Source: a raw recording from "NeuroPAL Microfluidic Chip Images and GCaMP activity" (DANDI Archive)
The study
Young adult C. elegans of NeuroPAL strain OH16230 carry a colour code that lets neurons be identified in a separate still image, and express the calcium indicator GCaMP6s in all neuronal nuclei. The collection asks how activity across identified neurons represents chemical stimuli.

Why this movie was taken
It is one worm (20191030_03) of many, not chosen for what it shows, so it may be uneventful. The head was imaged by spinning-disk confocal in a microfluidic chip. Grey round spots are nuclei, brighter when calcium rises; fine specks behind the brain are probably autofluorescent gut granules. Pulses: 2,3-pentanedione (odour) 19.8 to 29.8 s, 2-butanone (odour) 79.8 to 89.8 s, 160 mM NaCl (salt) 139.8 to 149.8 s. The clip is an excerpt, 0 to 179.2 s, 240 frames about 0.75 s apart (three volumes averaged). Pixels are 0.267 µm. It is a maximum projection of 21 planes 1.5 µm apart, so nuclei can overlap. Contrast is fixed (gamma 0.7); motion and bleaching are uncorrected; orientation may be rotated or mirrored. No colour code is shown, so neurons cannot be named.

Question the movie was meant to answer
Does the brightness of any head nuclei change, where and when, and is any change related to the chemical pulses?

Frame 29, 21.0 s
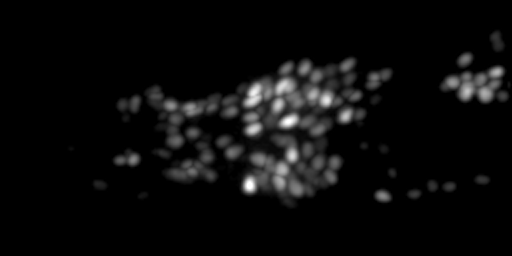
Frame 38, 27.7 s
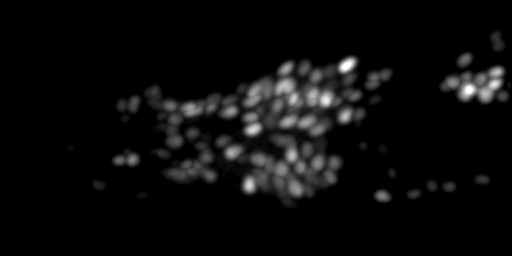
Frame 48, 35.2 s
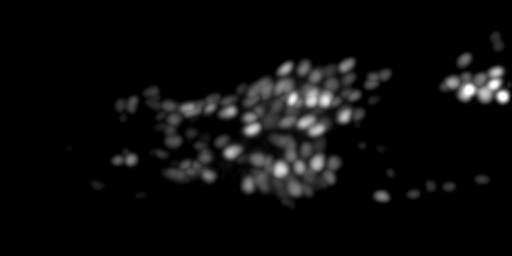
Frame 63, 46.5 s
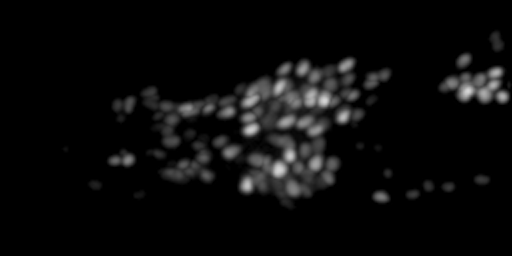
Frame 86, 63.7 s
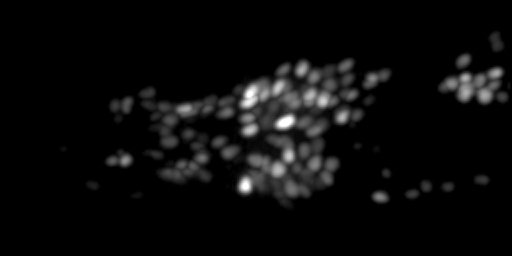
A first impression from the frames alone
One neuron rises at five of six edges across two odours and salt. Seen: it rises at pentanedione onset and removal, butanone removal, salt onset and weakly at salt removal, with only a small bump near 60 s otherwise. It fades within each pulse. Silence at butanone onset argues against a plain flow-switch response. Established: classic chemosensory neurons often signal onset or removal of particular cues. Inference: a broadly tuned change detector, a convergent interneuron, or two overlapping cells of opposite sign.

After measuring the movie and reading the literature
One worm neuron marks most chemical switches
In one worm, one head nucleus brightened at five of six chemical switches, both on and off, but not when the second odour arrived; each switch was given once, so whether this is a stable property of the cell is unknown.

What cannot be tested comes first: there is no colour code, no depth, no buffer-only pulse and only one presentation of each edge, so the identity and cause of this response are inference.

What is seen: one nucleus in the upper part of the head mass of one worm brightens at five of six chemical edges. The rises are 163% at pentanedione onset, 54% at its removal, 3% (nothing) at butanone onset, at least 281% at butanone removal, 195% at salt onset and 49% at salt removal. Noise is about half a grey unit and the largest spontaneous step 7.6, against 17 to 72 at the edges. It is 1 of 111 candidate points in this movie. The image does not jump at the edges. The first reader's observation stands.

Two details were missed. Onset rises reach half height in about two seconds, whereas the pentanedione-removal rise appears in the first frame. Butanone removal is answered about 2.4 s late. A second nucleus starts about one frame earlier and the median nucleus drifts up about 6% over the same seconds, so this may be a shared, network event.

Is it one cell? The salt-on, salt-off and butanone-off footprints agree (correlation 0.99, shifts 0.75 px or less). The pentanedione footprints agree less well (0.63 between on and off over the whole disc, 0.89 on the clean side). A dimming neighbour can explain this but was not proved to. The maximum projection could merge two nuclei stacked in depth, so a two-cell origin keeps about 15%. Averaging three volumes limits timing to about 0.75 s but cannot create these rises; display clipping only understates the largest. The excerpt does not affect the edges.

Is it general? The exact pattern appears in 0 of 5 other worms. Three of five hold nuclei with both onset and removal rises, one of them at five of six edges, but all three answer butanone onset and none rises at pentanedione removal. Mixed ON/OFF nuclei are thus not unusual in these six movies; this particular edge set was seen once.

The likeliest cause is a polymodal sensory neuron, perhaps ASH, whose on and off calcium peaks are published (PMC6062085) and which answers salt and osmotic steps (PMC8429449). Flow alone is unlikely, though butanone arrival has no independent check here and buffer switches weakly excite some neurons (PMC13661047).

The source papers could not be read. Left as possibly new is an edge preference that depends on the chemical within one cell; it needs repeats, z planes and the colour image.

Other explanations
Two overlapping cells, about 15%. For: onset rises are slow and off-rises at pentanedione and salt fast; pentanedione footprints differ as above, with best shifts differing by up to about 1.25 px from salt on. Against: a left-hand neighbour dimming from about 73 to 40 units could mask part of the pentanedione-on footprint in a maximum projection (inference), and the ON and OFF footprints for salt match. I did not measure how small a displacement this test can detect, and stacked nuclei at different depths stay possible.
Flow or pressure response alone, about 5%. Against: butanone onset gives 0.03 and butanone removal the largest, late rise. But no buffer-only pulse exists, and almost no nucleus in this movie answers butanone onset, so arrival of butanone at 79.8 s has no independent check here. PMC13661047 reports weaker ON/OFF responses to buffer switches; a contribution is possible.
Motion, bleaching or focus, under 2%: shifts at edges stay at the usual 0.1-0.2 px, and neighbours do not follow.
Chance: under 3% for the set. For the late butanone-off rise alone it is more plausible; against it, nucleus (252,175) starts about one frame earlier. The slow 6% general rise then also allows a network event.
Convergent interneuron, about 20%: would allow variable latency; the first-frame pentanedione-off rise is weak evidence for a cell near the stimulus.

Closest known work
Nearest opened: PMC6062085 (passages), which states that ASH has an 'on' calcium peak at delivery and an 'off' peak at withdrawal on microfluidic chips, and models it for 1 M glycerol. Same: one neuron with both peaks. Left over: two odours and moderate salt in one cell, one of them removal-only and late.
PMC8429449 (opened, passages): ASH NaCl and osmotic transients. Differs: 3 s pulses; no off response in passages read.
PMC13661047 (opened, passages): whole-brain ON and OFF sensory clusters for bacteria/buffer, weaker for buffer-only. Differs: ON and OFF are separate cells.
PMC13690342 (opened, passages): 1-octanol; ASH and BAG ON, AWC OFF; cites Lin et al. 2023 for broad odour tuning (not opened). Differs: no ON/OFF ASH in passages read.
PMC6894930 (search listing only): AIA integrates several sensory inputs.
PMC11593760 (opened): no match for off-response terms.

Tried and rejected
Two-cell test by footprint shape and shift: not excluded; pentanedione footprints differ, other three agree; depth and detection power untested. Partner search by correlation map: only nearby points (304,81) and (301,94), r 0.58 and 0.52, small amplitudes, probably spill-over (not tested). Global brightness jump: none matching the cell, but a slow rise of about 6% after butanone removal. First registration failed on a library argument, one batch gave no output; redone. Scan hit in 16006554 (424,141) is a single-frame speck, discarded.

